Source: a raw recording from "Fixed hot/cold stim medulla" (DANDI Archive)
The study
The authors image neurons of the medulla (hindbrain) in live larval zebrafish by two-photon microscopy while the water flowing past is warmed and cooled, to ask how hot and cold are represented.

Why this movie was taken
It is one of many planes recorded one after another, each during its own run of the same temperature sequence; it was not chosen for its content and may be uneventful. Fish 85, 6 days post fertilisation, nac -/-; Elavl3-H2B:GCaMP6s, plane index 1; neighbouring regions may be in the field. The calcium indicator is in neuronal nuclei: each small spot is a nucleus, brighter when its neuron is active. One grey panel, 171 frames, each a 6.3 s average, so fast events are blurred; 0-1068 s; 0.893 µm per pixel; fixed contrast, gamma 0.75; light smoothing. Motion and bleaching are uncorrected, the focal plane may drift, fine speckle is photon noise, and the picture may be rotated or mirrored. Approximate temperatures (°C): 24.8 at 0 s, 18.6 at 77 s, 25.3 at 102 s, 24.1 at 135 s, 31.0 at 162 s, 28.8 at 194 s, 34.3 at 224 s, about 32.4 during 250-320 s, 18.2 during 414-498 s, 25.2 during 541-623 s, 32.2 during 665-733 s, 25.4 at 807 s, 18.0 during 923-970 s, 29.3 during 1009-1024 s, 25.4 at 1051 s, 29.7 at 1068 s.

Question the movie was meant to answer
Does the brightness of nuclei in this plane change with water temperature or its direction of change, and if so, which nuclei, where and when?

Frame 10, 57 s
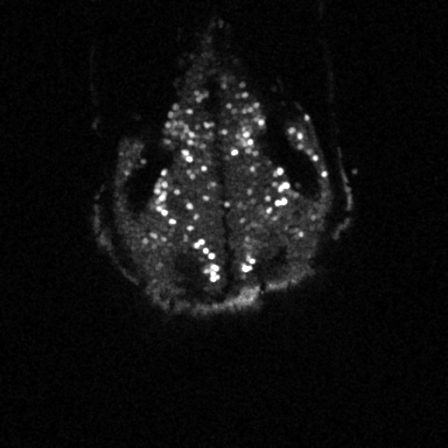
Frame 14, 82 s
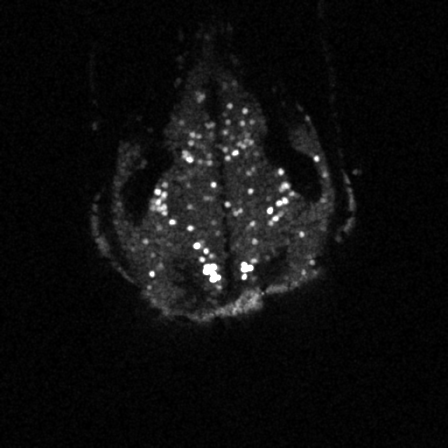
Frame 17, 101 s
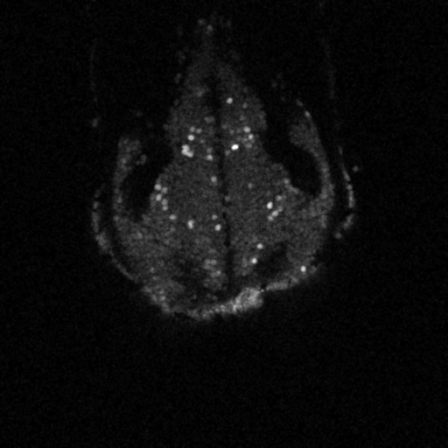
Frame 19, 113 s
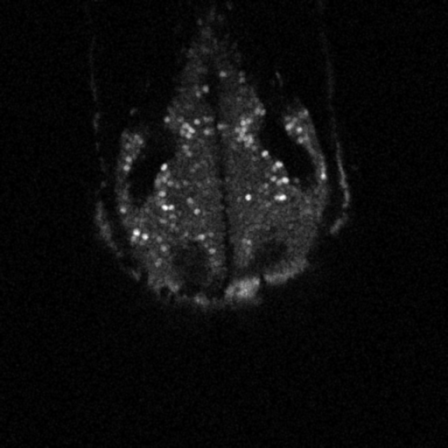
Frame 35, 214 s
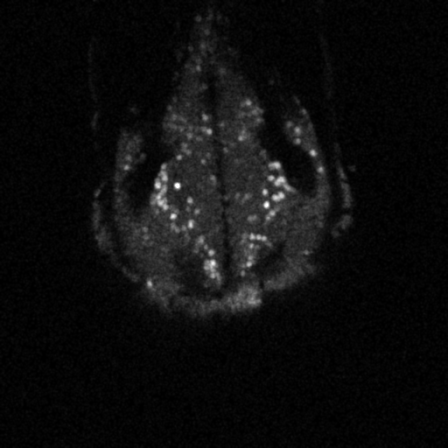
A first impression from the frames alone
A selected hindbrain population enters a strong, lasting state in all three cold episodes and shuts off at every rewarming. Seen: both clusters become the brightest nuclei in the plane in each cold episode (about 44-88, 383-509 and 873-980 s). They stay bright through two long 18 °C plateaus and fall sharply within about two or three frames on each rewarming, while many neighbours stay dim. Established: GCaMP brightness and kinetics depend on temperature, and nuclear calcium clears slowly. Inference: the selectivity and the repeated shutoffs argue for a circuit state held by cold and against a general indicator effect, although direct cold effects on calcium handling in these cells remain possible.

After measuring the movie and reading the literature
Cold switches on paired hindbrain cell groups
In one larval zebrafish, most of 19 nuclei in two groups beside the hindbrain midline brightened in all three cold periods and dimmed within about 25 seconds of rewarming, but only about half were clearly cold-preferring, and many other hindbrain cells brightened too.

What could not be tested comes first: there is no sensory ablation, spike block, calcium-insensitive label, swimming record or shuffled temperature order, so the cause of this brightening is open.

What is seen is firm. Of 19 nuclei beside the hindbrain midline, 18 brighten in all three cold episodes, and 13 of 18, 17 of 19 and 17 of 19 active nuclei lose over half their signal after the three rewarmings. The group median is about 165-205 in cold and drops roughly fourfold in three frames each time.

Temperature pushes the tissue through the focal plane by almost 20 pixels, but that does not produce the result. The second fall happens while surrounding structure matches the cold template at 0.989 or better, and well-matched frames give 199 below 20 °C against about 36 above 26 °C. The first fall is less well matched. Averaging to 6.3 s blurs timing, and 6 of 19 nuclei clip, which hides plateau shape; a plain local mean gives the same counts.

The claim of a selected cold population must shrink. Only 10 of 19 nuclei beat every neutral and 32 °C window, and 8 of 19 once the 34 °C peak is included; 18 of 19 also rise around that peak. Three quarters of detected nuclei in the plane brighten by over 20% in cold. Strictly cold-on nuclei occur in four of five other movies, 18 to 123 per plane, and in none of 264 nuclei in fish 90. The paramedian group itself recurs only in the adjacent plane of the same fish, in 5 nuclei.

A circuit state held by cold is not needed. A fixed function of temperature explains 91% of the group median, and, fitted on the first 623 s, predicts 85% of the rest. A latch adds nothing, and rate of change explains 1%. Single-nucleus fits are uneven, from 0.06 to 0.86. Long persistence is not special to this group.

The likeliest reading, inferred, is activity following absolute cold in a mixed population. PMC10310322 already reports cold-excited hind- and midbrain neurons. The main rival is direct: cooling to 11 °C gives a reversible hindbrain calcium surge (PMC8996001), and the broad brightening fits it. Fish 90 and the responses to heat speak against it as the whole story. A calcium-insensitive label would not separate these two; removing sensory input could.

What remains as new is position, and staggered recruitment whose order agrees between episodes 2 and 3 (rho 0.78) but not 1 and 2 (0.01). This is a repeatable example of a known kind.

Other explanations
1. Direct cold effect on calcium clearance or excitability, about 25%. For: PMC8996001 saw hindbrain nuclear GCaMP6s rise within about 30 s of cooling, with onset variable between neurons, reversing on rewarming; 66-85% of nuclei in the five movies of fish 85 and 88 exceed 1.2x in cold, including nuclei along the outer edge. Against: 18 °C is milder than 11 °C; fish 90 shows no general rise (median cold/25 °C 0.87); heat also excites many of these nuclei, which clearance does not predict.
2. Motor, arousal or breathing population, driven by thermal discomfort at both extremes, about 12%. For: responses to cold and to the 34 °C peak in 18 of 19 nuclei, warm flicker with weak left-right correlation 0.16-0.34. Against: sustained plateaus in cold only; no behaviour to test.
3. State latched by cold, about 6%. For: plateau-like traces. Against: static model suffices and drive never stops during the plateau; persistence is not special to this group (late/early plateau 1.02 against 0.40 for other cold nuclei, p=0.13; plane 2 0.89 against 0.61, p=0.66).
4. Focus drift, under 1%: matched frames. Drift may still shape the first offset and single-nucleus traces.
5. GCaMP thermal brightness alone, about 1%: tissue background rises roughly 5-40% in cold in fish 85 and 88 and falls in fish 90, against about 3-5 fold in the group.

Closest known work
PMC10310322 (opened), the nearest: cluster 12 is neurons excited by colder, absolute temperature, predominantly in hind- and midbrain of larval zebrafish with H2B:GCaMP6s. Same: preparation, indicator, cold-excited class without derivative. Differs: 22-30 °C random laser heating, no 18 °C plateaus, no paramedian group in the passages read. What is left as new is only position and behaviour at 18 °C.
PMC8996001 (opened): cooling to 11 °C gives a reversible, sustained nuclear GCaMP6s surge in pretectum and hindbrain. Same: cold-locked and reversing on rewarming, onset variable across neurons. Differs: colder, single exposure, attributed to impaired calcium efflux.
PMC13121368 (opened): only cites preoptic temperature work. 
PMC9946826 (not opened; search abstract): mouse cortical cool cells, different species and region.

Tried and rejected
Focus drift as cause of the shut-off: rejected. Cooling-rate coding: R2 0.01. Hysteretic latch: no better fit. Special non-adaptation of this group: medians suggested it, per-nucleus test did not support it. Purely cold-selective group: narrowed, because 18 of 19 nuclei also rise in the hot 207-250 s period. First automatic detection missed clipped nuclei and picked edge tissue; redone in a check. Averaging, clipping and projection: frames are 6.3 s averages that blur single events and bound offset timing to about one frame; the nuclei were picked on a plateau mean and read with a 5-px local maximum, but a plain 3x3 mean gives the same counts (10 and 18 of 19). Gamma was inverted before measuring. Neither can create a cold-locked threefold change, but clipping flattens plateaus. Anatomical identity not assigned.

